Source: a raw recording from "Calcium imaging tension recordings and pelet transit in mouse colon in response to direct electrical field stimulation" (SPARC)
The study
The authors stimulate excised adult mouse colon electrically and record tension, pellet transit and calcium signals to determine effects on motility. The colon is flushed and perfused with oxygenated Krebs-Ringer solution at 35 degrees.

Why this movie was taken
It is one of many recordings from the middle colon, covering nitrergic neurons, cholinergic neurons and interstitial cells of Cajal (ICC), during stimulation of the proximal colon (here 20 Hz for 10 s). GCaMP6f is expressed in nitrergic myenteric neurons (nNOS); grey is GCaMP, brighter when calcium rises. The file name suggests a 10x objective and a female (Fp95, probably age). Single widefield view, 479 frames, each the mean of 5, about 0.3 s apart, 0 to about 143 s if 0.06 is seconds per raw frame. Scale is uncertain (2.041 may be µm per pixel). Stimulus onset is not stated; the "30" in the name might be an onset in seconds, but this is unconfirmed. Averaging blurs fast signals; movement and bleaching are uncorrected, so tissue motion and focus shifts can mimic brightness changes. Contrast is fixed throughout, gamma 0.8. The recording was not chosen for its content and may be uneventful.

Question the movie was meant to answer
Does calcium in nitrergic myenteric neurons of the middle colon, or the position of the tissue, change around stimulation of the proximal colon, and if so when and where?

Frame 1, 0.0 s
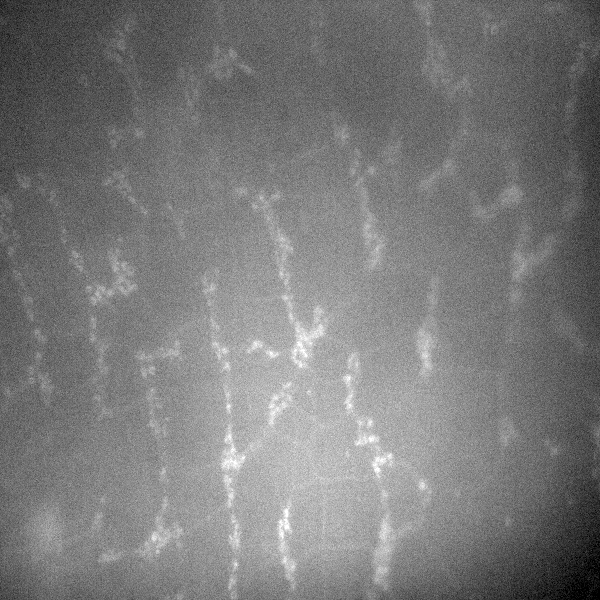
The GCaMP6f-expressing cells are nitrergic neurons of the myenteric plexus, the nerve network between the circular and longitudinal muscle. Their cell bodies cluster into narrow, roughly parallel ganglia with angled branches. In mouse colon such ganglia usually run around the circumference, so the long axis of these chains is probably circumferential. Faint strands between some ganglia are probably nerve fibre bundles. Cholinergic neurons, ICC and muscle are presumably present but unlabelled.

From other work, nNOS neurons are mostly inhibitory motor neurons, with some descending interneurons. Action potentials open calcium channels, and the calcium rise activates nNOS; nitric oxide then relaxes the muscle, partly through ICC. Stimulating the proximal colon should test whether excitation travels down the gut wall to recruit these neurons, and whether the muscle then moves the tissue.

At the outset, the neurons have enough resting GCaMP signal for many small cell bodies to be resolved, some as rings with a dimmer centre, likely the nucleus. No single ganglion stands out as strongly active, but one frame cannot separate resting calcium from ongoing firing. Ganglia in the central and lower field look brightest and sharpest, while others are dim or blurred; uneven illumination and a curved gut wall could explain this without any difference in calcium.

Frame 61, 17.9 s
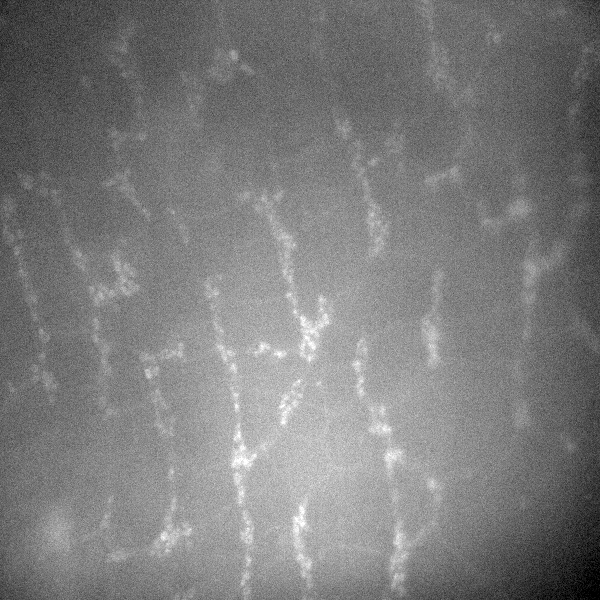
The gut wall is moving and deforming locally, with no network-wide calcium response in the nitrergic neurons. The ganglia shift slightly sideways and back around 9 s. By 12 s the central and right-hand chains have shortened along their long axis, by about 4 to 6% above and left of the central ganglion and 2 to 4% elsewhere, while the far-left chains keep their spacing. By 17.9 s most of this has reversed: those chains re-lengthen by 3 to 5%, and the lower ganglia have slid sideways. If the chains are circumferential, this small, unequal shortening and release suits a weak, local circular muscle contraction that then lets go, with some longitudinal pull, although tilting of the wall could contribute.

The movement is probably spontaneous if "30" in the file name means stimulation at 30 s, but that is unconfirmed. Ganglia soften or sharpen as they move, so most of their small brightness changes more likely reflect focus than firing. Two cells stand out from their neighbours: one in the upper right-of-centre ganglion for about two seconds around 4 s, and one in an upper left-of-centre ganglion at 17.9 s. Each is probably an isolated calcium rise, since neighbours do not follow.

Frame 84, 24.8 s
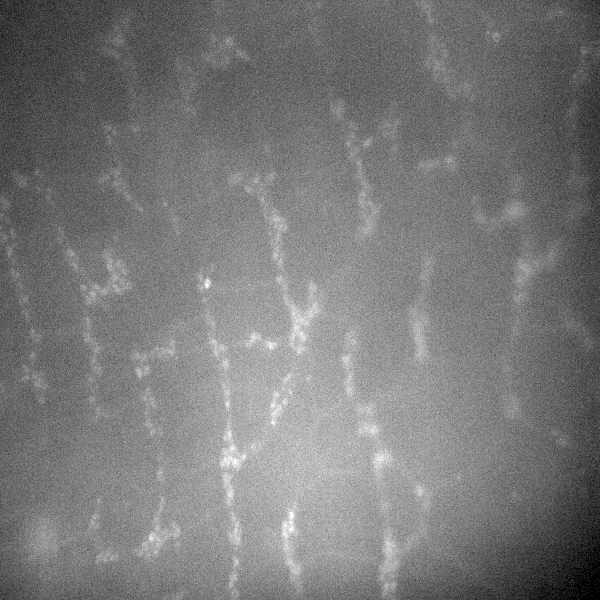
One nitrergic neuron, at the upper end of the long chain left of centre, has become active. It stands out sharply at 24.8 s but blended with its neighbours at 23.6 s, so its calcium rose within about a second. Nearby cells in the same chain do not brighten, so tissue motion is an unlikely cause. A brief burst of action potentials is the likeliest explanation, driven by synaptic input or possibly wall stretch. If stimulation starts at 30 s, this firing is spontaneous. There is still no network-wide response.

Meanwhile the wall is lengthening locally. The central upper ganglia move away from the lower ones, widening their spacing by roughly 5 to 10%, while chains at both edges change little along their length. The ganglia also drift sideways together, mostly before 20.3 s. The lengthening suits circular muscle relaxing after the earlier shortening, or passive stretch from neighbouring muscle. One firing cell cannot explain it, since the lengthening had begun before that cell lit up. Ganglia to the right of centre blur, probably as the wall tilts out of focus.

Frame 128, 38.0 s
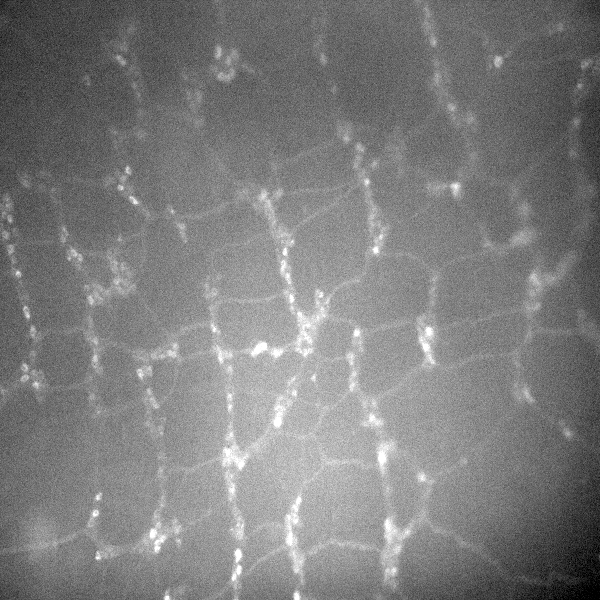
Nitrergic neurons across the whole field have switched from scattered firing to a network-wide calcium response. Until 36.2 s most cells are near baseline, apart from brief isolated brightenings such as one in the lower-left ganglion near 26 s. From about 36.5 s the strands linking the chains and then most cell bodies brighten together, and by 38.0 s cells in nearly every chain are lit. Focus alone cannot explain this, since ganglia that stay blurred brighten too. The lit strands confirm they contain nitrergic axons, and spiking axons probably admit calcium along their length. Neighbouring cells respond unequally, suggesting different synaptic drive or firing rates.

The response is almost certainly evoked. In four other recordings given the same train, two of nitrergic and two of cholinergic neurons, calcium also begins to rise at this same point on the clock. Proximal stimulation probably excites axons that reach this region directly or through synaptic relays; in other mouse colon work, nicotinic block with hexamethonium silences many, but not all, neurons recruited by focal stimulation (PMC6391068). The onset would fall at about 30 s, matching the file name, if the true interval were 0.05 rather than 0.06 s per raw frame, so the apparent lag is probably a clock error, not slow conduction.

Before the response, from 24.8 s onward, the central and right-hand chains had shortened by about 6 to 10%, more than half of it by 33.5 s. That shortening therefore mostly preceded the calcium rise.

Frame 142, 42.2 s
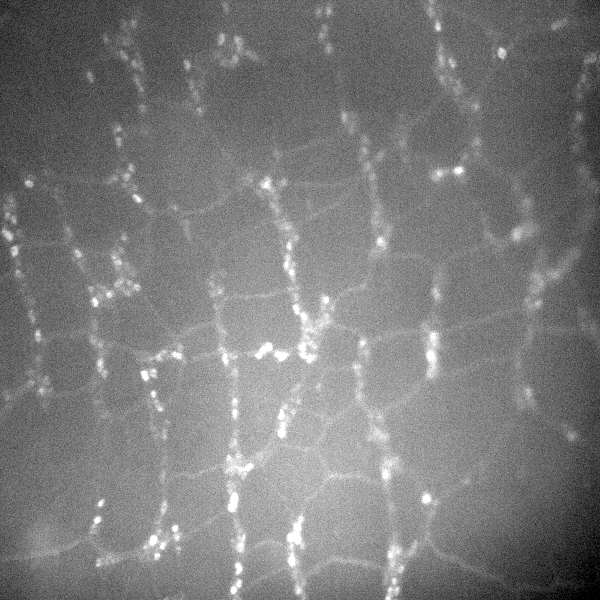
Nitrergic neurons remain active, but the network response has peaked and is changing in form. Signal across the ganglia peaks at about 40 s, some 3 to 4 s after it began, then starts to ease. The nerve strands look brightest around 38 to 39.5 s and are fainter by 42.2 s, while many cell bodies stay bright, including those in the central cross-linking ganglion. Axonal firing has probably slowed or adapted, with calcium clearing faster from thin axons than from cell bodies, although blurring of some strands adds to the fading. Individual cells still diverge: in the long chain left of centre, one below the branch point brightens by about 40 s and stays bright, suggesting continued or renewed firing.

The wall has stopped shortening and lengthens steadily along the chains, by 7 to 9% in the centre and right but only 2 to 3% on the left, while spacing between chains barely changes. If the chains are circumferential, this suits circular muscle relaxing. The reversal from shortening to lengthening came within about a second of the calcium rise in most central and right-hand chains, which fits nitric oxide release by these neurons; but similar lengthening occurred earlier without a network response, so passive recovery from the preceding shortening remains possible.

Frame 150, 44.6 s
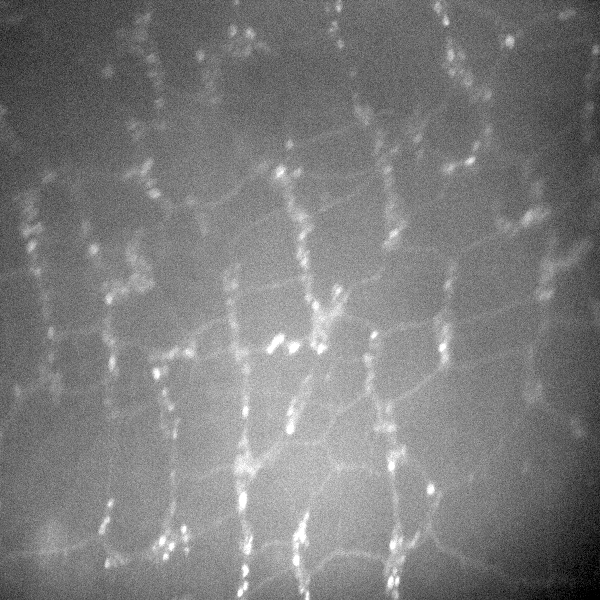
The nitrergic neurons stay active, though their response is waning, while the gut wall begins to move faster. The paired cells in the central cross-linking ganglion remain bright throughout, but signal above rest across the ganglia falls by about a quarter between 42.2 and 44.3 s, while the tissue is still sharp. Firing therefore probably continues at a lower or adapting rate. The extra dimming at 44.6 s is mostly blur: it appears in one step, chiefly in the upper and left ganglia, and cells there look smeared, while the lowest ganglia stay sharp.

The wall first drifts sideways, with the left-hand chains moving furthest, so spacing between chains narrows slightly. Between 44.3 and 44.6 s, the central and upper ganglia jerk along the chain axis. Overall, the chains left of and at the centre lengthen by about 4 to 6%, while those on the right barely change. This suits continued local relaxation or, given the abrupt finish, a pull from neighbouring muscle starting to contract. The abruptness fits mechanical pull better than nitric oxide relaxation alone, which would probably be smoother.

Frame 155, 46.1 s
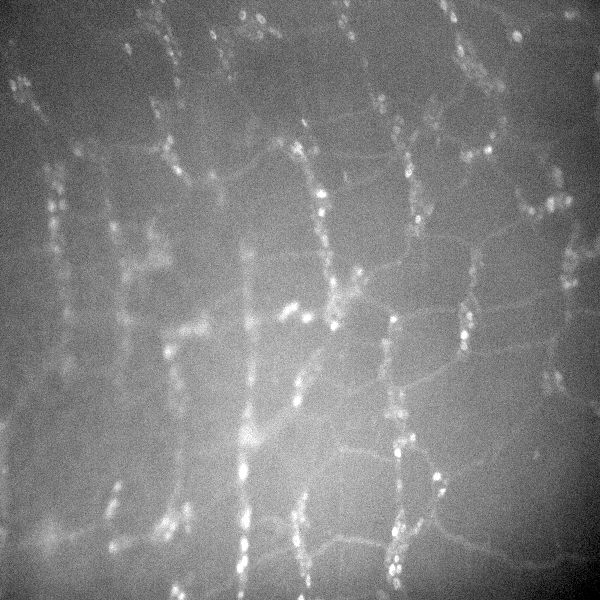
The gut wall is now being pulled along, while the nitrergic neurons show no clear new network response. Almost all ganglia travel toward the upper right of the view, advancing steadily. The central and left-hand ganglia move furthest along the chain axis and the top ones least, so the upper left-of-centre region shortens by roughly 8%. Elsewhere, chain lengths change by only a few percent. The lower ganglia shift less sideways, adding some shear. This suits muscle contracting near or beyond the upper edge and dragging its neighbours; it weakens uniform nitric oxide relaxation as the explanation, though bulk displacement of the tube could contribute.

The paired cells in the central ganglion stay bright, so their calcium remains high. Upper ganglia sharpen, blur at 45.5 s and sharpen again, supporting blur as the cause of the earlier dimming, while lower-left ganglia defocus as the wall probably tilts. One cell in the central upper chain stands out from 44.9 s, even through the blur, so it may have fired again.

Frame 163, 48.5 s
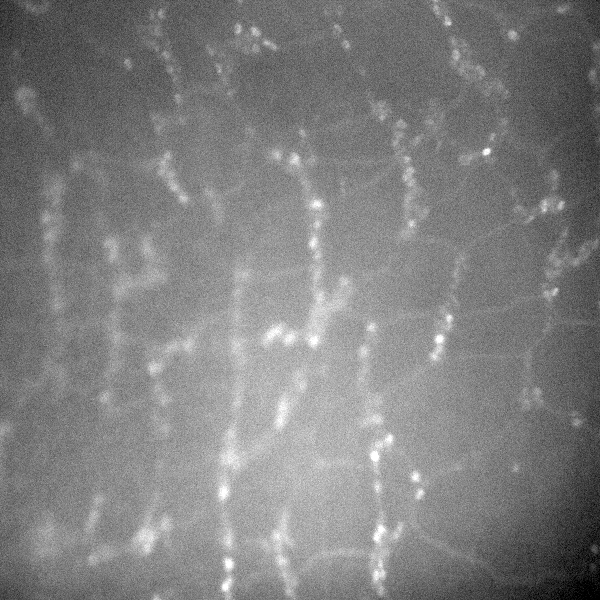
The pull on the gut wall reverses while the nitrergic neurons hold a sustained calcium plateau. Averaged over the ganglia, calcium signal settles at roughly a third of its peak rise and does not decline between 46.1 and 48.5 s, so many neurons are probably still firing at a steady, reduced rate. The central paired cells stay bright despite blurring, so their calcium remains elevated. Many connecting strands fade as nearby ganglia soften from 47.3 s, so focus loss prevents reading this as axons falling silent.

Ganglia edge along their earlier path until about 47.0 s, then travel back along the chain axis, fastest by 47.6 s. Sideways movement of the lower and central ganglia dominates afterwards. Left and central ganglia return furthest along the axis, while right-hand ones barely shift; the top ganglia hardly move sideways. The wall therefore shears or rotates more than it changes length: the chain left of centre lengthens by about 3 to 5%, while the others change by only 1 to 2%.

This suits the contracting muscle releasing its pull, with the wall recoiling or a neighbouring region now pulling. Uneven longitudinal muscle tension could supply the sideways component. Nitric oxide may aid the release, but this cannot show it.

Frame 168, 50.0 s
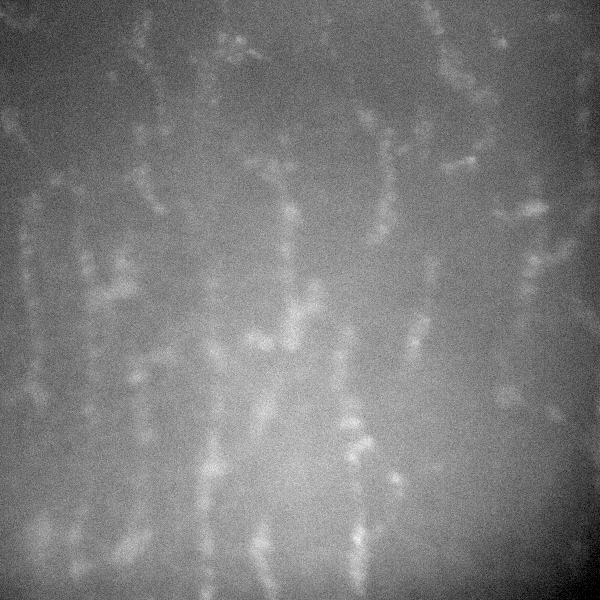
The evoked response of the nitrergic network is ending. Calcium signal across the ganglia holds its plateau until 48.7 s and then falls within about a second and a half. The fall begins while the upper right ganglia and the lower right chain are still sharp, and their resolved cells dim in place by 49.6 s, so it is not only blur. In four other recordings of this protocol, calcium also drops at this moment, including one whose tissue was still motionless. The simplest reading is that the stimulus train has just stopped, and the neurons with it; the roughly 12 s between rise and fall becomes about the stated 10 s if the clock runs some 20% long.

The gut wall meanwhile slides as a sheet, accelerating from 48.8 s. Nearly all ganglia shift across the chains toward the left of the view, central ones roughly twice as far as the uppermost, so the wall shears and bows, while the chains shorten by only about 1 to 2%. If the chains are circumferential, this slide runs along the gut's length, which suits longitudinal muscle pulling or releasing outside the view more than local circular contraction, though displacement of the whole tube is possible.

By 50.0 s most cell bodies and strands have also softened together as the wall tilts through focus, so the final faintness mixes real calcium clearance with defocus.

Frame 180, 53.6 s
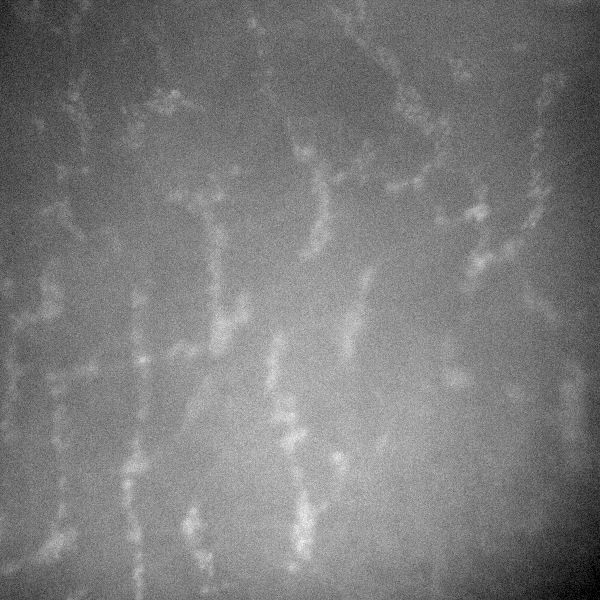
The circular muscle is probably contracting now, since the nitrergic ganglia are drawn together along their chains. The upper ganglia descend while the lowest edge upward, shortening the central and right-hand chains by roughly 12%, with up to 18% in the upper left-of-centre region. This shortening is steady and slows only after 53.0 s, whereas the sideways slide is mostly over by 51.2 to 51.8 s. Spacing between chains widens by about 5%, as expected if circumferential narrowing squeezes the wall longer along the gut.

The contraction begins within a couple of seconds of the network's calcium fall near 49 s, as the stimulus train apparently ends. Other recordings of the same protocol also move vigorously straight after that fall, so it is probably an evoked off-response, not chance spontaneous motility. In other gut preparations, contraction often rebounds when nitrergic inhibition ends; excitatory motor neurons released from restraint could contribute, and nothing here separates the two.

The nitrergic network shows no new synchronous response. A cell in a right-hand ganglion brightens at about 51 to 52 s and fades, and one at a left-hand strand junction stands out abruptly at 53.0 s. Both may have fired briefly, though sharpening left-hand chains make focus a rival explanation.

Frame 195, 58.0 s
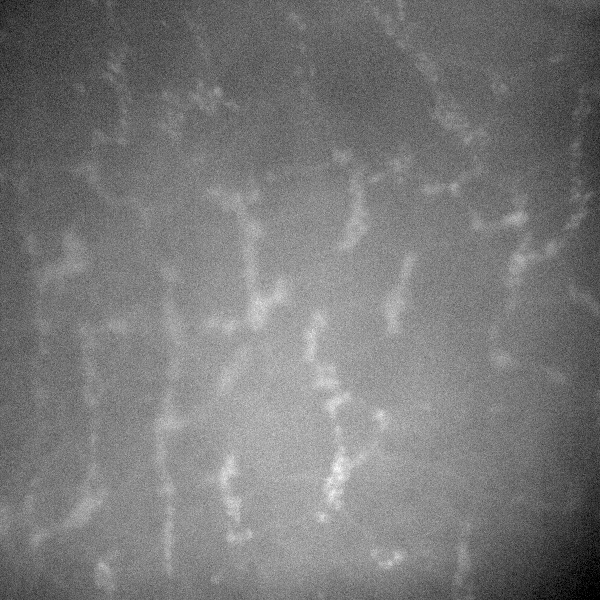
The circular muscle probably keeps contracting, now mainly beneath the central and lower ganglia. After barely moving until 54.4 s, the lower ganglia travel steadily toward the upper ones and nearly stop after 57.4 s. Central and right-hand chains shorten by a further 13 to 14% or so. The top ganglia hardly move along the axis, and the left-hand chains shift mostly as a unit, with little shortening. The contraction is therefore local, and the slowing after 53.0 s was a pause rather than its end.

The wall also slides back rightward, most strongly after 56.5 s, reversing part of the earlier slide. Spacing between chains widens by about another 5%, again fitting circumferential squeeze that elongates the wall, while the slide suits longitudinal pull or tube displacement.

The nitrergic neurons show no synchronous response. One cell in the upper left-of-centre ganglion stands out at 55.6 to 56.5 s, then fades, possibly a brief burst, though focus also changes then. The lower central cells become separable through focus rather than firing.

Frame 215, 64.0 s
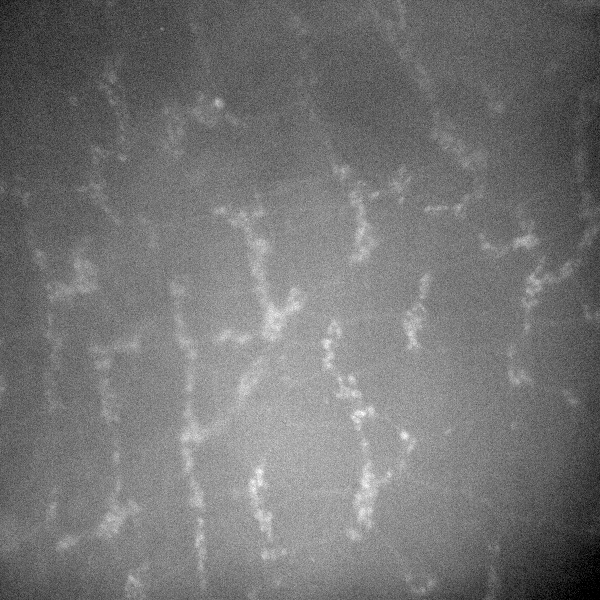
The circular muscle probably stops shortening the wall and begins to let go. The upper and central nitrergic ganglia first move toward the lower ones, so the central chain shortens by a few percent more up to about 60 to 61 s. The lower ganglia then move away, mostly after 61.9 s, and by 64.0 s the chain is back near its 58.0 s length. Most of the earlier shortening therefore persists. The wall also keeps sliding rightward, with the lower ganglia travelling furthest and the top ones hardly moving sideways; this shear suits uneven longitudinal pull or tube displacement.

The nitrergic network shows no synchronous response, but two separate neurons stand out. One in the upper left-of-centre ganglion is bright from 58.9 s onward while its neighbours stay dim, and one on the side branch of the lower central chain becomes more prominent from about 61 s. Sustained or repeated firing is likely, most clearly in the upper cell, because sharpening focus separates many cells in the lower chain and could exaggerate the second.

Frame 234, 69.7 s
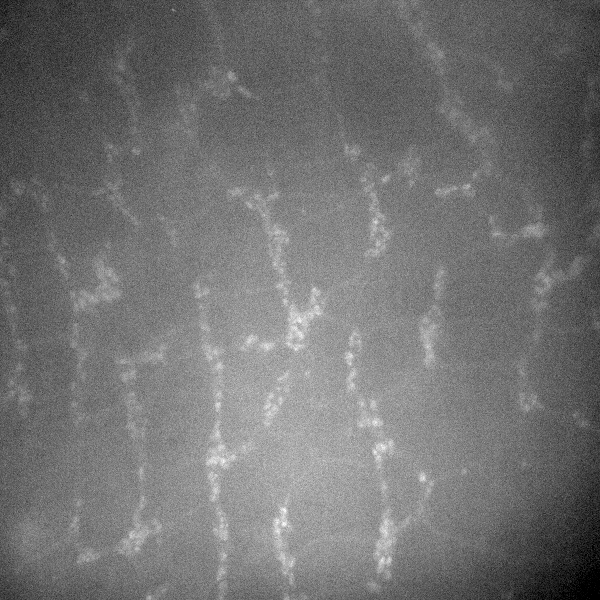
The circular muscle is now clearly relaxing, and the nitrergic ganglia are carried apart along their chains. The upper ganglia ascend while the lower ones descend, fairly steadily throughout, so the central and right-hand chains lengthen by roughly 20%. This undoes most of the shortening of about a quarter that built up between 50 and 60 s. The left-hand chains lengthen much less, by about 4 to 12%, so the region that contracted most is also recovering most. Spacing between chains narrows by around 4%, the reverse of the earlier squeeze-driven elongation, which supports the circumferential reading.

The nitrergic neurons show no synchronous response as the wall lets go. The two cells that had stood out, in the upper left-of-centre ganglion and on the lower side branch, instead become less prominent by 69.7 s, probably as their firing slows, although focus changes too. Cells in the central and left-hand junction ganglia become separable through sharper focus. Relaxation could therefore be passive as excitation ends; tonic nitric oxide release remains possible but is not shown.

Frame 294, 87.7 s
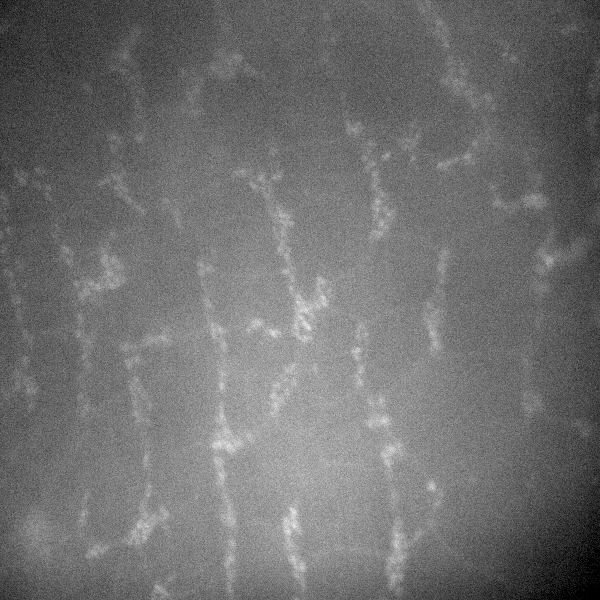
The circular muscle finishes relaxing, then the gut wall resumes brief, rhythmic shortening without another sustained contraction. The right-hand nitrergic chains lengthen by another 9 to 12%, mostly by 75.7 s, the central ones by about 4% and the left-hand ones by 2 to 3%. The region that shortened from 50 to 60 s is therefore probably near its 50 s length again, consistent with a local contraction fully released.

Nearly all ganglia later shift together, up and leftward between 78.7 and 81.7 s, then mostly back by 84.7 s. During this excursion the chains shorten by about 5 to 9% on the right and 8 to 12% in the centre and left of centre, while spacing between chains widens by 4 to 6%. That pattern suits a transient circular contraction squeezing the wall longer, as in the larger contraction before, although bulk displacement of the tube adds to it. A smaller swing in the same direction follows at about 87 s.

The nitrergic network shows no new synchronous response, and the lower chains dim mainly through blur. Two small spots in separate upper right-hand ganglia are bright at 81.7 s; the stronger lasts about a second, probably an isolated burst during the shortening. Recovery thus needs no renewed network-wide burst of inhibitory firing.

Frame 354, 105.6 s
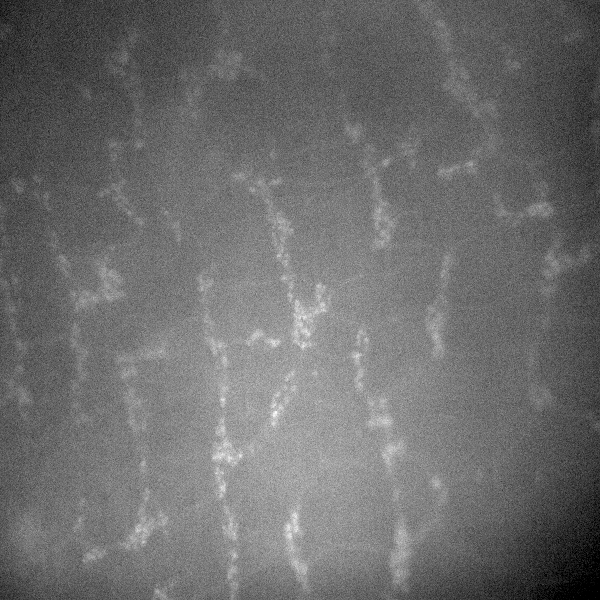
The gut wall shortens and recovers rhythmically, with no sustained contraction, and the nitrergic network gives no synchronous calcium response. The lower and central ganglia swing up and leftward at about 92, 97 and 103 s and settle back between swings, so the cycle repeats every 5 to 5.5 s on this clock. The strongest swing shortens the central and right-hand chains by about 10% between 99.6 and 103.2 s; most of this is regained by 105.6 s, while the uppermost and left-hand ganglia move much less. Weak circular contractions explain this best, though muscle pulling from outside the view could add to it.

The regularity suits a myogenic pacemaker. In other mouse colon work, interstitial cells of Cajal along the submucosal border fire calcium transients about 15 times a minute and pace the neighbouring muscle (PMC7806270); this cycle is about 11 a minute, or 13 to 14 if the clock runs some 20% long. Those cells are unlabelled here, so the link is a guess.

Cell bodies smear together at 102.6 s and separate again at 105.6 s, so that dimming is defocus. One neuron at the lower tip of the oblique central ganglion then stands out more than at 99.6 s; it may have fired, although neighbouring cells sharpen too.

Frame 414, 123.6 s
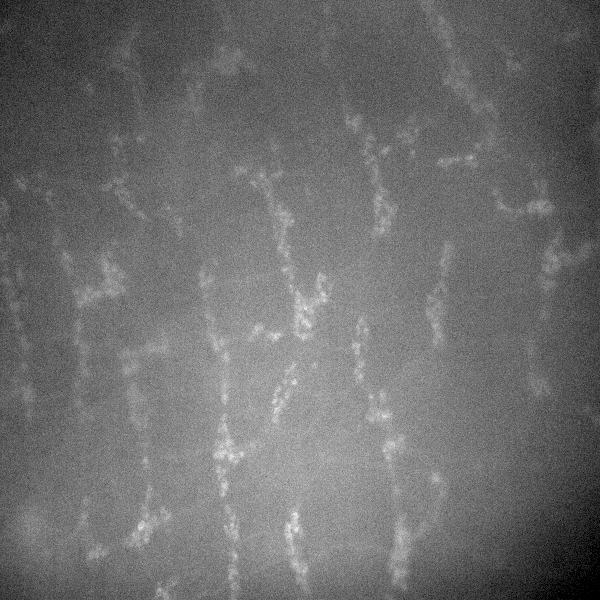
The gut wall keeps shortening in brief pulses, while nitrergic firing stays confined to scattered cells. Lower and central ganglia swing up and leftward at about 108.6 s, return downward by 111.6 s and stay there until 117.6 s, so one expected pulse is missing or too weak to see. They then swing more strongly by about 120.5 s and partly recover by 123.6 s. In this second swing the central and right-hand chains shorten by roughly 13%, and the lower ganglia move much further than the uppermost ones; the first is weaker, about 7 to 8% left of centre. Both begin to reverse within about 3 s, which suits weak circular contractions, possibly myogenic and paced by ICC, though pull from outside the view remains possible.

Two neurons fire separately. One of the pair in the small cross-linking ganglion left of centre is bright from at least 115.4 s to 117.6 s and has faded by 123.6 s. One at the upper end of the oblique central ganglion lights up at about 121 s, after the strong shortening has passed its peak, and fades by about 124.5 s. Their neighbours do not brighten, so brief bursts of firing are more likely than refocusing, and the second could reflect stretch as the wall re-lengthens, which is a guess. The bright tip cell of the oblique ganglion has faded by 108.6 s, consistent with brief firing, though focus also changes. None of these cells recruits the network.

